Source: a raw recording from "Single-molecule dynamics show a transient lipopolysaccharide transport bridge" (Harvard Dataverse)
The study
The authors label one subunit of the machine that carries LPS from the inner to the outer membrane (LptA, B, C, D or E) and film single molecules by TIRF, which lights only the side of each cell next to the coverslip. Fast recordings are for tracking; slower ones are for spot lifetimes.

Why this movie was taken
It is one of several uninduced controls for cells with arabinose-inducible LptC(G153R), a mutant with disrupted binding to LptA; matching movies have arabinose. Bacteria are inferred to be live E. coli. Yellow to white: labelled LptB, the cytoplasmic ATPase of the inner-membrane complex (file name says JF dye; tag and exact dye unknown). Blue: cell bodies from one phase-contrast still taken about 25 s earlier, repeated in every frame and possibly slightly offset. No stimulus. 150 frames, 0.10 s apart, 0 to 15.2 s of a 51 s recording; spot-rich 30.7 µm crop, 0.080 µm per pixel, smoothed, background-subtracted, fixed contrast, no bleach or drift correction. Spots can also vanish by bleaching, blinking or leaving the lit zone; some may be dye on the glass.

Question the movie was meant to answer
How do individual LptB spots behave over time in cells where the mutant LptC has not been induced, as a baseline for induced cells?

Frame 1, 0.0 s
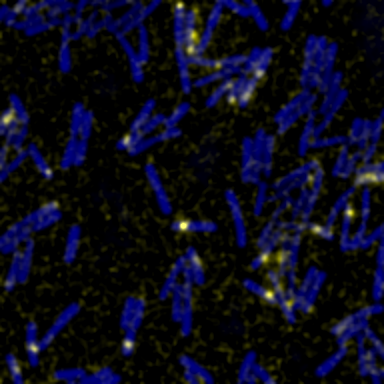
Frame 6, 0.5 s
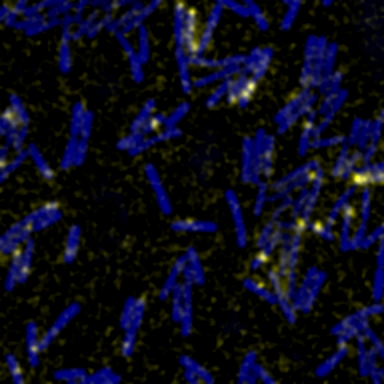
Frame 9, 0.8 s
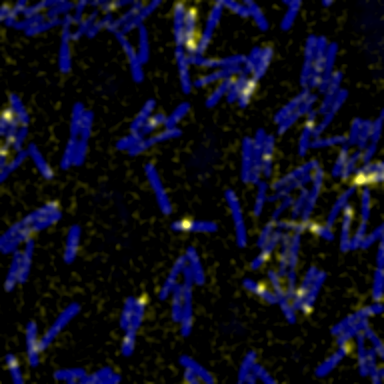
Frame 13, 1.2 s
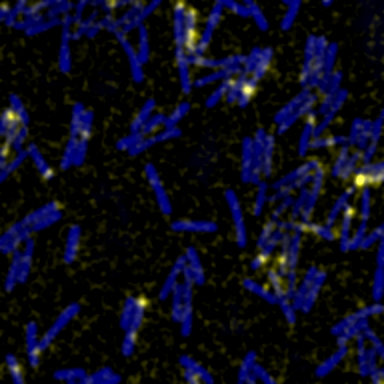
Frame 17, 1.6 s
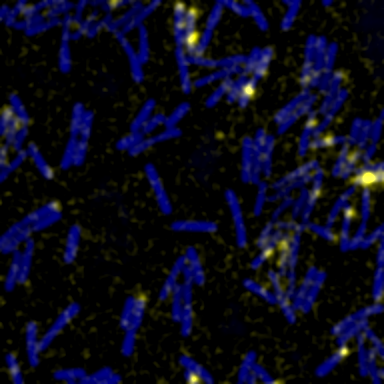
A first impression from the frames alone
LptB appears to use two separate holding sites about 0.45 µm apart in one cell. Seen in frames: the focus holds one place from 0 to 2.6 s. At 3.0 s it sits about 0.4 µm farther along the cell, then goes dark. It is back near the first place at 4.7 s and moves between about 5.2 and 6.9 s. From 7.3 to 15.2 s it is held tightly within about 0.1 µm of the place reached at 3.0 s. The notes record the shift and the return, but not that the long second hold matches the brief 3.0 s position. Inference: if this is one molecule, an inner-membrane complex may hop between two nearby anchors, such as two LptD-ended bridges. Dye fixed to the glass would not move like this. Two copies blinking alternately at two fixed sites would look the same.

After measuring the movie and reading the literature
A transporter spot stops, wanders, and stops again
In one bacterium (one such spot in six movies), a glowing mark on part of the LPS export machine stayed put for 2.5 seconds, slid, went dark, reappeared wandering, and settled about half a micrometre away for at least 8 seconds; it did not jump between just two fixed points, and what held it is unknown.

What is missing comes first. No outer-membrane partner was imaged, so docking is untested. The spot was dark for about 0.8 s, so one identity is inferred. The cell outline is one still and the cell's haze was too faint, so slip of this one cell is not excluded. This is one spot, chosen by eye.

The observation is partly right. The spot is still for 2.5 s, slides for about four frames, goes dark, reappears at 3.9 s wandering, and is still from 7.1 s to the end. After correcting a slow drift of about 1 px seen in other spots, the two holds are 0.54 um apart, each steady to about 0.03-0.04 um.

The key detail fails. The position before darkness is 0.16 um from the later hold, and the 'return' at 4.7 s is one frame of wandering. Between holds, 32 of 36 frames lie at neither site. Two fixed emitters, in any mix, fit poorly in 28 of 36 frames, against 1 of 200 simulated two-emitter frames. Two fixed anchors, or two blinking fixed copies, are therefore rejected.

The best reading is arrest, release, slow movement and arrest. A walker as mobile as the spot was in between (D of 0.02 um2/s or more) makes a 25-frame hold in at most 0.3% of simulated runs and a 79-frame hold in none of 3,000. Against this, a much slower walker does make such holds (33% for 25 frames at 0.005), the mobile D comes from few steps, and light is 15-25% lower while mobile, which suits movement away from the glass or a different molecule. The 0.8 s pause means nothing by itself. A second molecule after the gap keeps about one chance in four.

Could processing create it? Smoothing, twofold enlargement and a static background cannot move one spot by 7 px while others stay, but they correlate neighbouring pixels and make fit errors only relative. The crop covers 15 of 51 s, so the second hold's end and any bleaching step are unseen, and its 8 s is a minimum.

The strict pattern occurs in 1 track in the main movie and in 0 of 5 others; the finder recovers this spot in 33 of 40 random pastes. It is uncommon, not proven unique. Three looser hits viewed in other movies were not clean.

The source could not be opened, but its title, a 'transient' bridge, makes such behaviour expected. The nearest opened paper shows single TOM complexes stopping and going in an artificial membrane. What may be left is one example of an LptB spot stopping at two places, worth following through the full 51 s with an LptD co-label.

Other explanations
1. Two copies at two fixed sites, alternating or overlapping: against, 32/36 frames at neither site and poor fits in 28/36 versus 1/200 in simulated two-emitter frames. <0.05.
2. First molecule slides and is lost at 3.0 s; a second appears at 3.9 s, wanders and stops at B. For: complete dark gap; first fits after it are about 0.2-0.4 um from A; 15-25% less light while mobile. Against: same small region, and B has nearly the light of A. About 0.25, not excluded. Then no single molecule was seen to stop twice.
3. The cell slipped or wobbled with a still molecule. Against: persistent spots in other cells do not jump. For: cannot be measured for this cell. About 0.10.
4. Stage drift: rejected.
5. Dye on the glass: unlikely, because the spot moves.
6. Arrest by peptidoglycan mesh, crowding or an aggregate instead of a bridge: not testable here; compatible with everything seen.

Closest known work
Nearest opened: PMC9114391 (passages): single TOM complexes stop and go, and stop again at the same position when they cross it twice. Same: repeated arrests of one complex, disappear and reappear. Differs: mitochondrial protein in an artificial bilayer on gel; here the re-stop is at a different place. 
PMC5147803 (passages): TonB confined within about 0.27 um and FepA within 0.18 um in live E. coli. Same: inner-membrane protein confined, possibly by periplasmic mesh. Differs: population confinement, no hold-move-hold track in the passages read. 
PMC9769973 (passages): stationary and mobile T3SS populations in live Yersinia. Differs: cytosolic exchange. 
PMC12498426 (passages): calls Lpt jellyroll contacts transient and lists the source in its references; no live tracks in the passages read. 
PMC10842706 (source): could not be opened. 
Left as new: at most one example of an LptB spot stopping at two places; this may already be in the unread source.

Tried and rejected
Two fixed sites: alternating null and any-mix image fits with a simulated control both fail. The first two-emitter comparison lacked a control and used one more parameter for the free spot, so a check replaces it. Stage drift: fails. Cell haze as a test of slip: too faint, uninformative. First positive control used the looser rule at empty places; repeated under the strict rule at random places, 33/40. First diffusion null covered only 35 frames; repeated for 150 frames and lower D, which showed the long-hold argument fails below D about 0.01. Looser-rule candidates: hazy rod, crowded group, creeping spot, and a second main-movie candidate in a crowded group: not clean. Induced versus uninduced counts: no claim (contrast, date, crowding differ). Literature searches found no repeat-docking LptB track.

